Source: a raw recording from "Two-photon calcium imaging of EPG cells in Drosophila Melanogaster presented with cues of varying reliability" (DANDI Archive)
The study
The authors image EPG (head-direction) neurons in head-fixed Drosophila walking on an air-supported ball, with a visual stripe and/or wind as direction cues, to study how cue reliability shapes the head-direction signal and how cues are combined and learned.

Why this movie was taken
One of many recordings, not chosen for what it shows. Adult female, fly 44, 60D05/GCaMP7f (brighter when calcium rises). Wind is the only cue, in closed loop (it moves with the fly's turns), after a block pairing stripe and wind. The protocerebral bridge runs across the frame; each half maps the full circle of directions. Top: fluorescence, mean of 12 planes. Bottom: rise above each pixel's 20th percentile in this clip, so steady signal is removed; leftover brain movement can show. Two-photon; 183 frames, 0-59.5 s, about 0.33 s apart (3 volumes averaged), rigid motion correction, smoothing, fixed contrast. Scale not recorded; the view is rotated and may be mirrored. Cumulative ball heading (degrees): about 0 until 9 s, -219 by 16.5 s, near -215 to 21 s, -283 by 28.5 s, -332 by 31.5 s, about -325 from 33 to 52.5 s, -344 at 54 s, then about -343.

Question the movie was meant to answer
Where in the bridge is EPG activity over time, and how, if at all, does it relate to the fly's turning with only wind as a cue?

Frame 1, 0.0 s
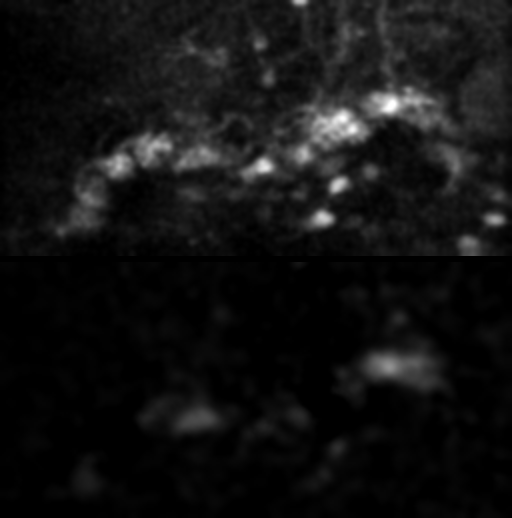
EPG neurons receive input in the ellipsoid body, where they tile a circle of directions, and send axons to the protocerebral bridge, the arched row of glomeruli filmed here. The left and right halves of the bridge each carry a copy of the circle, so one heading should appear as two activity bumps, about half a bridge apart, that slide the same way along it. From other work, recurrent excitation and broad inhibition, partly through Delta7 neurons, sustain the bump. PEN neurons push it around when the fly turns, and ring neurons anchor it to sensory cues. Here wind alone must anchor it, after training with a stripe, so the test is whether the bump follows turns and holds when the fly stops.

The fly is not turning now, and the network already holds a paired signal. GCaMP7f is elevated in medial glomeruli of one half and, more strongly, in middle-to-lateral glomeruli of the other, a spacing that fits two copies of one heading. Weaker rises elsewhere could be real activity or residual movement. Other glomeruli look bright in raw fluorescence but show little rise, so their signal is mostly steady baseline. The compact bright spots beside the bridge are probably cell bodies. One frame cannot show whether wind sets this position.

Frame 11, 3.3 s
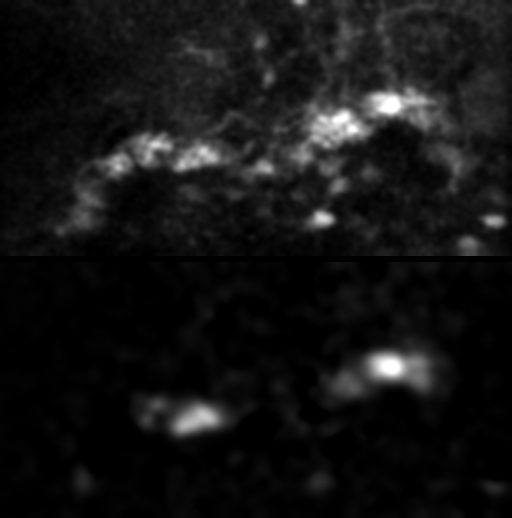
The EPG network holds its heading estimate in place, then raises its activity sharply without moving the peaks. GCaMP7f stays modest in the same two groups of glomeruli through 2.6 s, then climbs in both halves together by 3.3 s, and the raw fluorescence rises there too. Weaker calcium also spreads into neighbours, medial to the peak in the stronger half and lateral to it in the other. That is the same direction along the bridge, as two copies of one heading should behave, but the peaks have not shifted.

Ball heading is still near zero, so this is a change in bump strength rather than a tracked turn. In other recordings EPG bumps grow when flies move faster, so the fly may have begun walking forward or become more aroused; forward speed is not given here. Some cell bodies and fine processes changed appearance at 3.3 s, so slight brain movement may contribute, though it would not easily brighten matched sites in both halves. The weak midline signal seen at the start faded and was probably not part of the bump.

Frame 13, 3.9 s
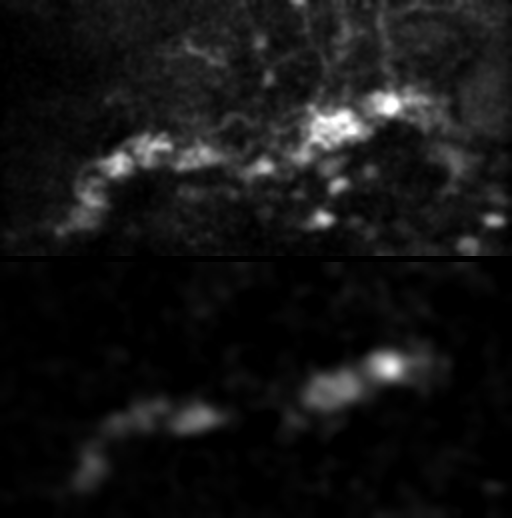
The EPG bump is losing height and spreading to one side, so the network's heading estimate is becoming broader and starting to lean while the ball heading stays near zero. GCaMP7f falls at both peaks. It rises in the glomeruli just medial to the peak in the stronger half, and in a chain reaching the lateral end of the other half. The shoulder lateral to the stronger peak fades as well. Both copies therefore lean the same way along the bridge, mostly by 3.6 s, though the original peaks still stand.

Since the fly has not turned appreciably, this looks more like drift or a loosening of the bump than turn tracking. Weak anchoring by wind alone could allow it, but a small turn or a change in wind input cannot be excluded. The 3.3 s surge was brief, and its spread now looks like the start of this lean. Raw fluorescence rises in the newly active glomeruli too, although slight brain movement may add to the pattern.

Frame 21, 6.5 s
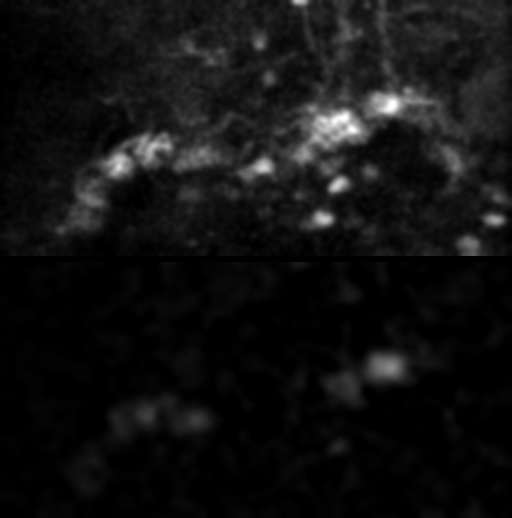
The EPG bump completes its lean, swings back toward its starting position, and then loses strength in both halves of the bridge. The lean peaks near 4.9 s: GCaMP7f drops at both original peaks while the glomeruli medial to the stronger one, and the lateral end of the other half, stay active. From 5.2 s the original peak dominates the stronger half again. Activity at the other half's lateral end fades, leaving a weak, broad copy there, and by 6.5 s both copies are dim.

With ball heading still near zero, the excursion was not turn tracking, and its reversal argues against lasting drift. Wind could have pulled the bump back, but a preferred position within the recurrent network would look similar. The shared dimming suggests less drive to the whole ring, probably from slower walking or lower arousal. GCaMP7f decay lags firing, so spiking probably fell earlier. A spot beside the bridge, likely a cell body, rises weakly from 5.2 s; slight movement could explain it.

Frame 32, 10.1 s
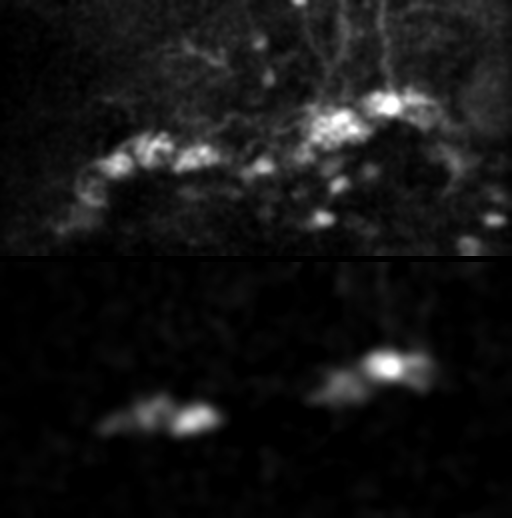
The EPG network holds a weak heading estimate while the fly is not turning, then reactivates it strongly as a turn begins. GCaMP7f stays low through 8.8 s in the same glomeruli of both halves, so the bump persists at reduced strength. It starts to rise by 9.5 s and surges in both halves by 10.1 s, just after ball heading leaves zero.

The weaker half's activity now concentrates in its medial glomerulus. In the other half the main peak stays put but gains a lateral shoulder. Both copies thus lean the same way along the bridge, opposite to the earlier lean. PEN neurons driven by the turn could be starting to push the bump, with calcium lagging. However, the medial peak was also part of the starting pattern, so much of this may be recovery of the original bump. The surge probably reflects renewed walking; one strong frame cannot yet show tracking.

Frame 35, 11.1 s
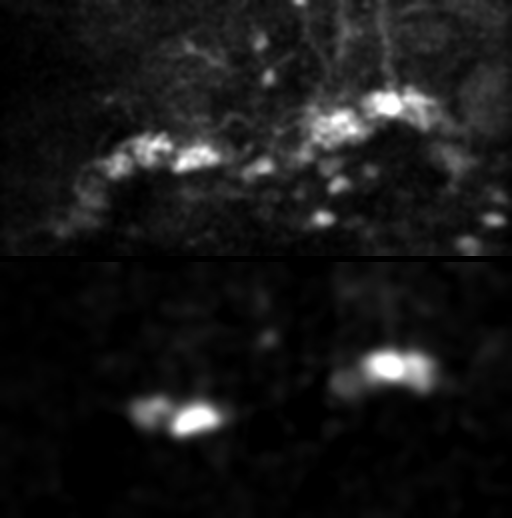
The EPG bump grows stronger and narrower, and its weight shifts further along the bridge as the fly turns. GCaMP7f climbs most clearly at the peak nearer the midline, up to 11.1 s; the stronger peak was already at the top of the display range, so its further growth cannot be judged. In the stronger half the lateral shoulder rises while the glomerulus medial to the peak fades, after a brief rebound at 10.8 s. In the other half the medial glomerulus intensifies and the most lateral activity disappears.

Gain on the leading side with loss on the trailing side, matched in both halves, is more than a uniform rise in excitability and strengthens the case for a shift over simple recovery. It is also the direction in which this fly's bump travels for turns of the same sign in a separate stripe recording. PEN input during the turn is probably pushing the bump while broad inhibition suppresses the trailing flank, though moving wind input could do the same. The peaks still occupy the same glomeruli, so the shift is less than one glomerulus, roughly 45° of heading, while the fly has already turned about 60°. The bump therefore seems to lag, and GCaMP7f decay would add to that.

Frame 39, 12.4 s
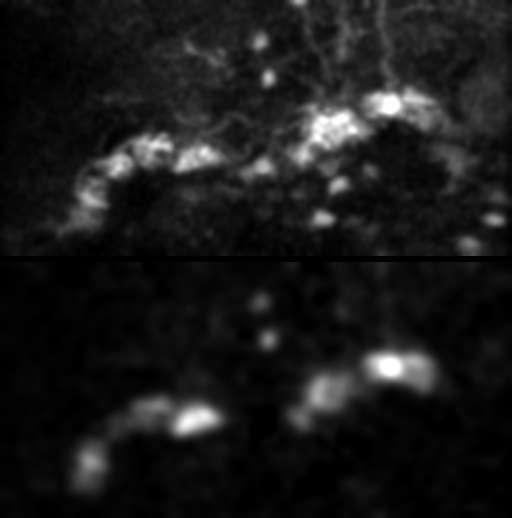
The EPG network is starting to move its heading estimate to a new part of the circle while the old bump still stands, so both halves of the bridge now show two zones of activity. From 11.8 s GCaMP7f rises at the lateral end of one half and in medial glomeruli of the other. Both grow through 12.4 s while the old peak nearer the midline weakens; the stronger old peak is still at the display ceiling. Raw fluorescence rises at both new sites, so neurons there are newly recruited. The two probable cell bodies also brighten, but they began at about 10.5 s with the surge of the old bump and more likely belong to it, with slow somatic calcium.

By the shorter route this shift runs opposite to the lean at 11.1 s, and opposite to the way this fly's bump travels for the same turn sign in a separate stripe recording. Continued travel that way would need the lateral end of the stronger half and the midline end of the other to light up, but both stay near baseline. The fly has turned about 110° by now, more than two glomeruli, while the old bump has hardly moved. A jump is therefore likelier than a PEN-driven slide. Changed wind input competing with a lagging bump could cause it, but that is a guess.

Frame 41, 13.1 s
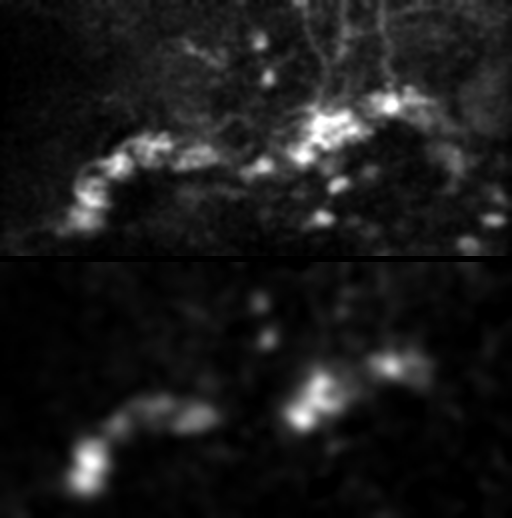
The EPG network completes the handover: the heading bump now sits in the new zone in both halves, and the old one is dying away. GCaMP7f at the two old peaks falls steadily from 12.4 s, while the lateral end of one half and the medial glomeruli of the other become the strongest sites by 13.1 s.

Within each new zone, activity also moves on. The outermost glomerulus of one half and the more medial glomerulus of the other were weaker at 12.4 s but have caught up with or passed their neighbours. This order fits travel by the shorter route. A bump wrapping the other way should have entered those glomeruli first, after crossing the lateral end of one half and the midline end of the other, which stay near baseline. In a stripe recording from the same fly those sites shone strongly when the bump wrapped through them.

The move is about three to four glomeruli (roughly 135–180°), made mostly within a second and against the direction expected for this turn. PEN drive alone should not push the bump that way. A jump, perhaps triggered by wind from a new angle, fits better. Intermediate glomeruli rise only weakly, as expected if one bump fades while another grows, although slow calcium decay blurs the path.

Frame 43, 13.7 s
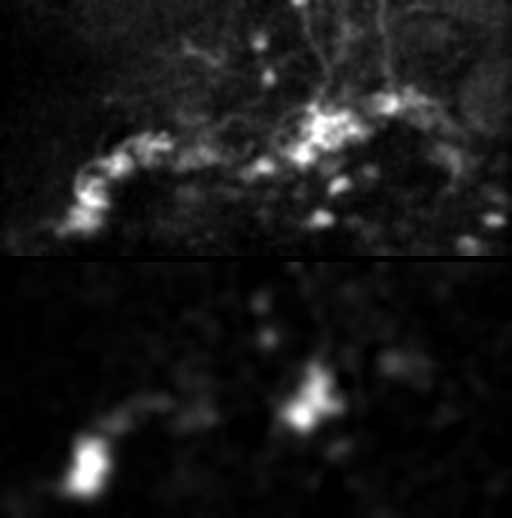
The EPG network settles back to a single heading estimate, with one compact bump in each half of the bridge. GCaMP7f at both old peaks fades to faint remnants by 13.7 s. The lateral end of one half and the medial glomeruli of the other stay strong, so this is selective silencing rather than a loss of overall drive. Broad inhibition, probably partly through Delta7 neurons, would let the new bump suppress its rival. The old signal falls by about three quarters over the last second, so part of it may be GCaMP7f decaying after firing had already stopped.

The new bump's weight still edges onward: the outermost glomerulus of one half brightens, as does the more medial one in the other half, while its lateral neighbour does not gain. This small matched shift continues the direction of the jump, against the one expected from PEN drive in this turn, so it looks like the new bump settling into place, or moving wind input. The two probable cell bodies dim slightly while the bump stays strong, as expected if they belong to neurons of the old zone.

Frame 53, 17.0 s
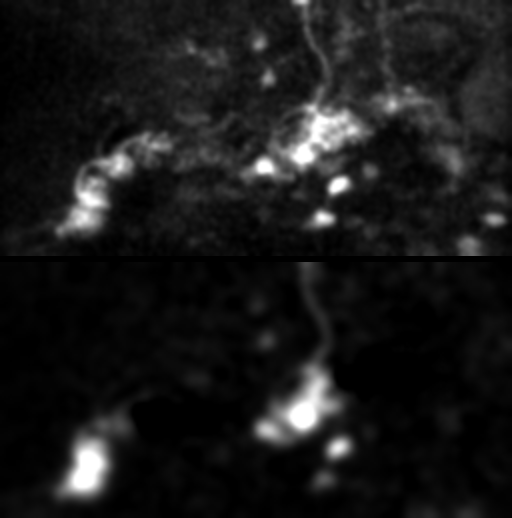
The EPG network now holds its heading estimate nearly steady: GCaMP7f stays strong at the lateral end of one half and in the medial glomeruli of the other, while the last traces of the old bump are gone by about 15 s. The fly turns a further 60° or so between 13.5 and 16.5 s, more than one glomerulus, yet the bump does not follow. Tracking is therefore loose here. The jump at 13.1 s seems to have placed the bump near where the turn would end, since a 219° turn finishes 141° from its start the other way round, about three glomeruli. A wind-anchored target could explain that, but one endpoint cannot prove it.

A thin neurite reaching the medial bump brightens over about 3 s while one beside the old bump dims in raw fluorescence, as expected if each belongs to neurons of that zone, with calcium lagging in the neurites.

At 17.0 s a compact spot nearest the midline and likely cell bodies below the bridge brighten together in a single frame, just after the turn ends. The lateral copy does not change, so this is probably a small axial shift of the brain as the fly changes posture, not a shift of the bump.

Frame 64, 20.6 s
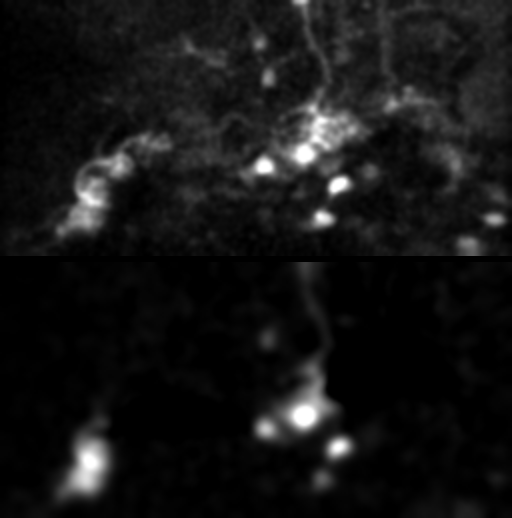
The EPG network keeps its heading estimate in place for another 3.6 s while the bump gradually narrows and loses some strength. GCaMP7f declines in the lateral copy and on the flank of the medial copy, and the weak flank medial to the lateral copy disappears by about 19 s. The peak of the medial copy stays at the top of the display range, so a small loss there would not show. With ball heading near -215°, this fits a held heading in a fly that is not turning. As before the turn, strength eases without loss of position, probably because walking or arousal drive drops. Recurrent excitation could sustain this bump, but steady wind could too.

The lateral copy's outermost part fades more than its medial neighbour, while the other copy loses its lateral flank instead, so the two changes do not match and this is not convincing movement. The neurite dims slightly with the bump. The compact midline spot and the probable cell bodies stay bright at the level they reached at 17.0 s, as a lasting small shift of the brain would leave them.

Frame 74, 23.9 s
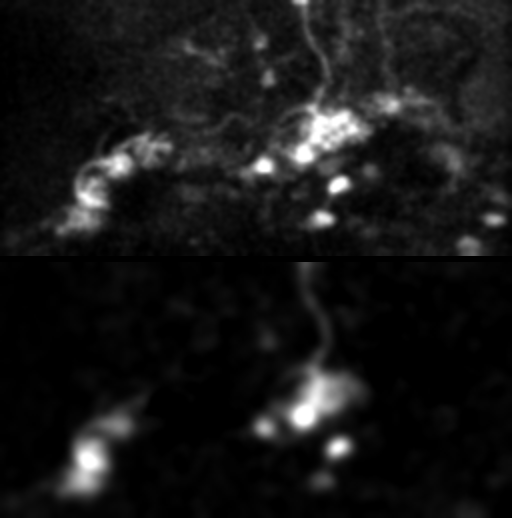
The EPG network shifts its heading estimate after the long hold, and the lateral copy briefly regains strength as it does so. GCaMP7f stays close to the old pattern to 21.9 s. By 22.9 s it has spread into the glomerulus medial to the lateral copy and into the lateral side of the medial copy, and it persists in both to 23.9 s. The outermost part of the lateral copy dims meanwhile. Both copies thus lean the same way along the bridge by less than one glomerulus, with raw fluorescence rising too.

The fly has begun turning again: heading passes -224° at 22.5 s and is near -237° at 24 s, about 23° or half a glomerulus in total. The lean has the right size and direction, matching the lean at 11.1 s and the way this fly's bump moves for the same turn sign in a separate stripe recording. PEN drive from the renewed turn therefore probably pushes the bump, though shifting wind could contribute. Unlike the jump at 13.1 s, this is what turn tracking should look like, at least at small scale.

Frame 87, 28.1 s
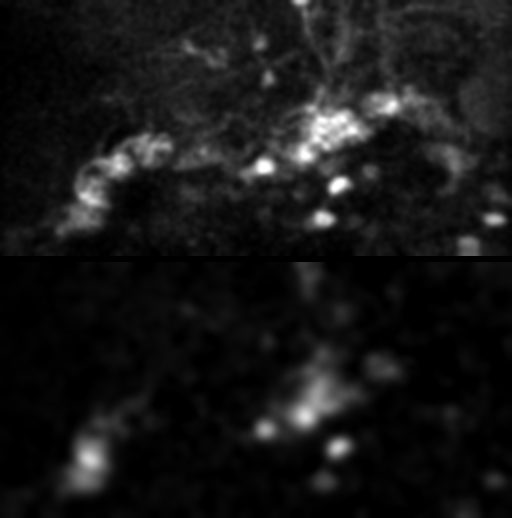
The EPG network fails to consolidate the shift seen at 23.9 s: the bump stays near its earlier position, fluctuates and ends weaker. GCaMP7f dims in both halves to a low at 25.5 s, then rebounds abruptly at 25.8 s in the outermost part of the lateral copy and the medial peak of the other. The leading shoulder of each copy weakens by 26.2 s, so the lean briefly reverses. The shoulders partly return by 26.8 s, and both copies then fade. The midline spot and a cell body dip and recover in the same frames, so a brief brain shift sharpens this fluctuation.

Meanwhile heading falls steadily, from -237° at 24 s to -252° at 25.5 s and -281° at 27 s. The total since 21 s is almost 70°, about 1.5 glomeruli, so the bump is lagging or undertracking the turn, as weak wind anchoring might allow.

From 27.8 s a weak new site appears lateral to the medial copy, in the direction expected for this turn. Its rise is gradual and the movement-sensitive spots show no step, so it is probably real calcium, although its partner in the other half is still barely visible.

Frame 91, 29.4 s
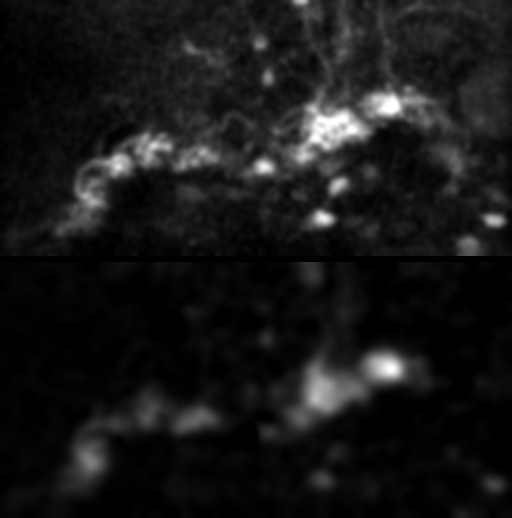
The EPG network now moves its heading estimate back toward the zone it held at the start. GCaMP7f at the site lateral to the medial copy climbs steeply from 29.1 s and is the strongest by 29.4 s, so its faint appearance at 28.1 s was a real first sign. In the other half, activity creeps medially from the fading lateral copy, reaching the next glomeruli by 29.1 s and the one near the midline by 29.4 s. The trailing glomerulus of the medial copy fades. The round midline spot and a probable cell body also drop, but together and sharply, so a small brain shift probably explains them.

This matched, stepwise advance suggests a PEN-driven slide, though old and new zones still overlap. It runs in the direction this fly's bump takes for the same turn sign in a separate stripe recording. Heading falls from -283° at 28.5 s to -324° at 30 s, nearing a full rotation, so a return to the starting zone fits tracking with lag. The bump is retracing the part of the circle it jumped across at 13.1 s, not completing a lap as the fly nearly does. Wind nearing its original direction could equally be recalling it.

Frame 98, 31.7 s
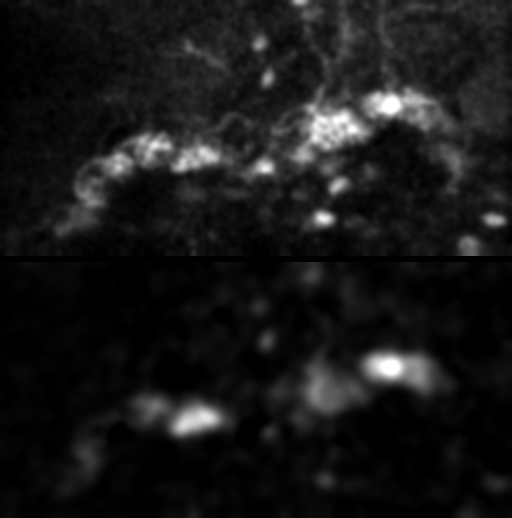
The EPG network largely completes its return to the zone it held at the start, but through a slow handover rather than a quick switch. GCaMP7f keeps the newly dominant site strong in one half, while the glomerulus nearest the midline in the other half climbs unevenly and becomes clearly dominant at 31.7 s. The old zone fades raggedly: its lateral copy wanes over about 2 s, while the broad medial copy hardly weakens until it drops at 31.7 s. The old bump fell away in about a second at 13.7 s, so indicator decay alone is unlikely to explain this; some old-zone neurons probably kept firing until inhibition from the new bump prevailed.

Heading reaches about -332° by 31.5 s, 28° short of a full rotation, so a return to within roughly one glomerulus of the start fits the endpoint well. The mismatch at 28.1 s was therefore more likely lag than lasting undertracking. PEN drive and returning wind direction would both predict this endpoint. A shoulder lateral to the strongest peak grows at 31.7 s as the other half's medial glomerulus also brightens, but one frame cannot establish further travel.

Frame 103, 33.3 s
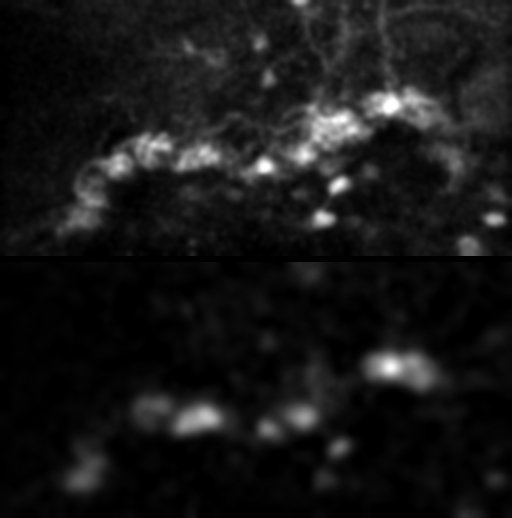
The EPG network finishes clearing the trailing side of its old bump and then holds the restored heading estimate as the turn ends. GCaMP7f in the broad glomerulus medial to the strongest peak fades smoothly from 32.0 s and is nearly gone by 33.3 s, while the main peaks stay in the same glomeruli and weaken only modestly. The shoulder lateral to the strongest peak dips and recovers without a clear new partner in the other half, so it shows a bump shared between glomeruli rather than further travel. Ball heading changes by only about 7° over this interval, which fits a hold.

By 32.4 s calcium also rises at the lateral end of one half and at compact sites near the midline of the other. These lie in or near the old zone, so a weak rival bump may be returning. However, a probable cell body below the bridge brightens as others above it dim, so slight axial brain movement could explain much of this.

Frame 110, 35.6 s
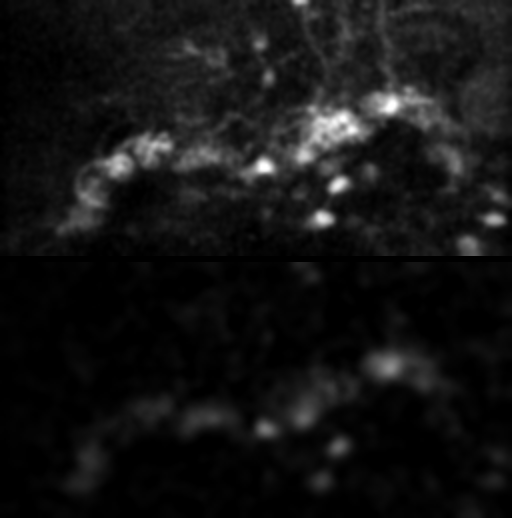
The EPG network keeps its heading estimate in place as the fly stops turning, but the bump then loses strength in both halves of the bridge. GCaMP7f holds at the same main peaks through 34.7 s. The copy near the midline then fades from 35.0 s, and the stronger copy drops mostly between 35.3 and 35.6 s, leaving a flatter profile with the peaks still recognisable. Raw fluorescence falls at both sites, so this is a real loss of signal.

The bump also dimmed without displacement while heading was steady at 6.5 s, and more mildly by 20.6 s, which again suggests falling drive to the ring, probably from slower walking or lower arousal. Ball heading stays near -325°, so a bump held by recurrent excitation and one pinned by steady wind would look alike.

The possible rival bump does not take over as the main one weakens: its lateral-end signal fades, and the compact midline sites and probable cell bodies merely persist. The glomerulus medial to the stronger peak only flickers.

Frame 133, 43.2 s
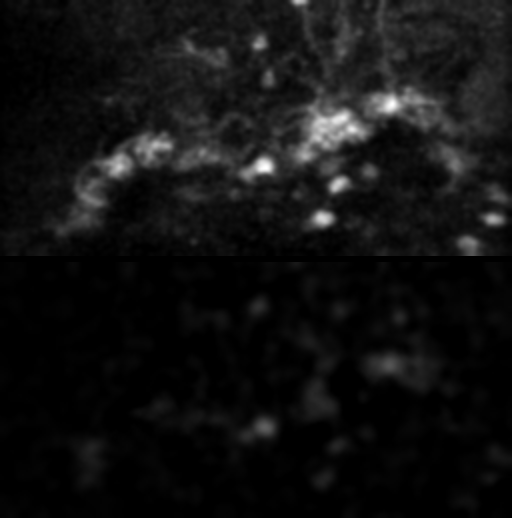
The EPG network lets its heading bump sink close to baseline while the fly is not turning, and the estimate briefly loosens on the way down. GCaMP7f declines over several seconds, far slower than the fade of about one second at 13.7 s, so firing itself is probably tapering as drive to the ring falls.

Around 39.2–40.5 s the main peak becomes weaker than the broad glomerulus medial to it, while the lateral end of the other half stays visible and its copy near the midline dims. This matched lean resembles the one at 4.9 s and points toward the old zone. By 41.8 s the main peak leads again. With heading near -325°, a weak bump wandering or a rival briefly competing is likelier than turn tracking, though at this amplitude slight movement could contribute.

By 43.2 s the stronger copy persists faintly in its original glomerulus, but its partner is barely detectable. Low signal here means near each site's baseline, not silence, so whether a paired estimate survives is uncertain.

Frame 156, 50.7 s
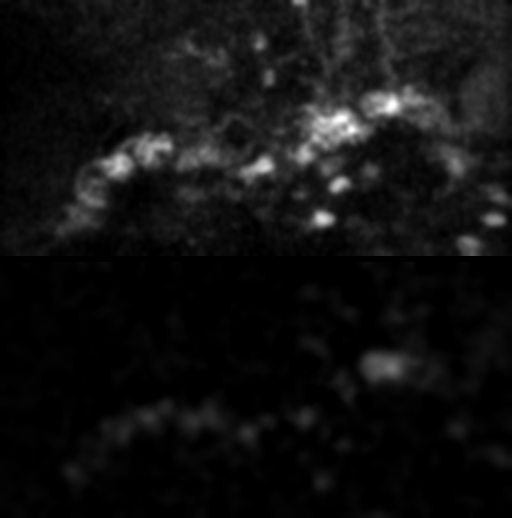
The EPG network keeps a weak paired heading estimate alive while the fly is not turning, which answers the doubt I raised at 43.2 s. GCaMP7f at the main peak recovers at 44.5 s, is mostly low from 45.1 to 47.1 s apart from one brief flicker, and rises again from 47.4 s, always in the same glomerulus. The partner glomerulus near the opposite midline brightens around 44.5 s and again from 47.4 s. This shared waxing and waning in matched places fits a common drive acting on one low bump, perhaps small changes in walking or arousal, rather than separate noise in each half.

With ball heading near -325°, the position is held, although recurrent excitation and steady wind remain inseparable. The rival zone does not take over: the glomerulus medial to the main peak reappears only weakly at 47.1 s, and the round midline site fades by 50.7 s.

By then the partner copy is spread thinly over several glomeruli while the main copy stays compact. The estimate is therefore poorly defined in that half, though slight movement may contribute, since the midline site also changes shape.

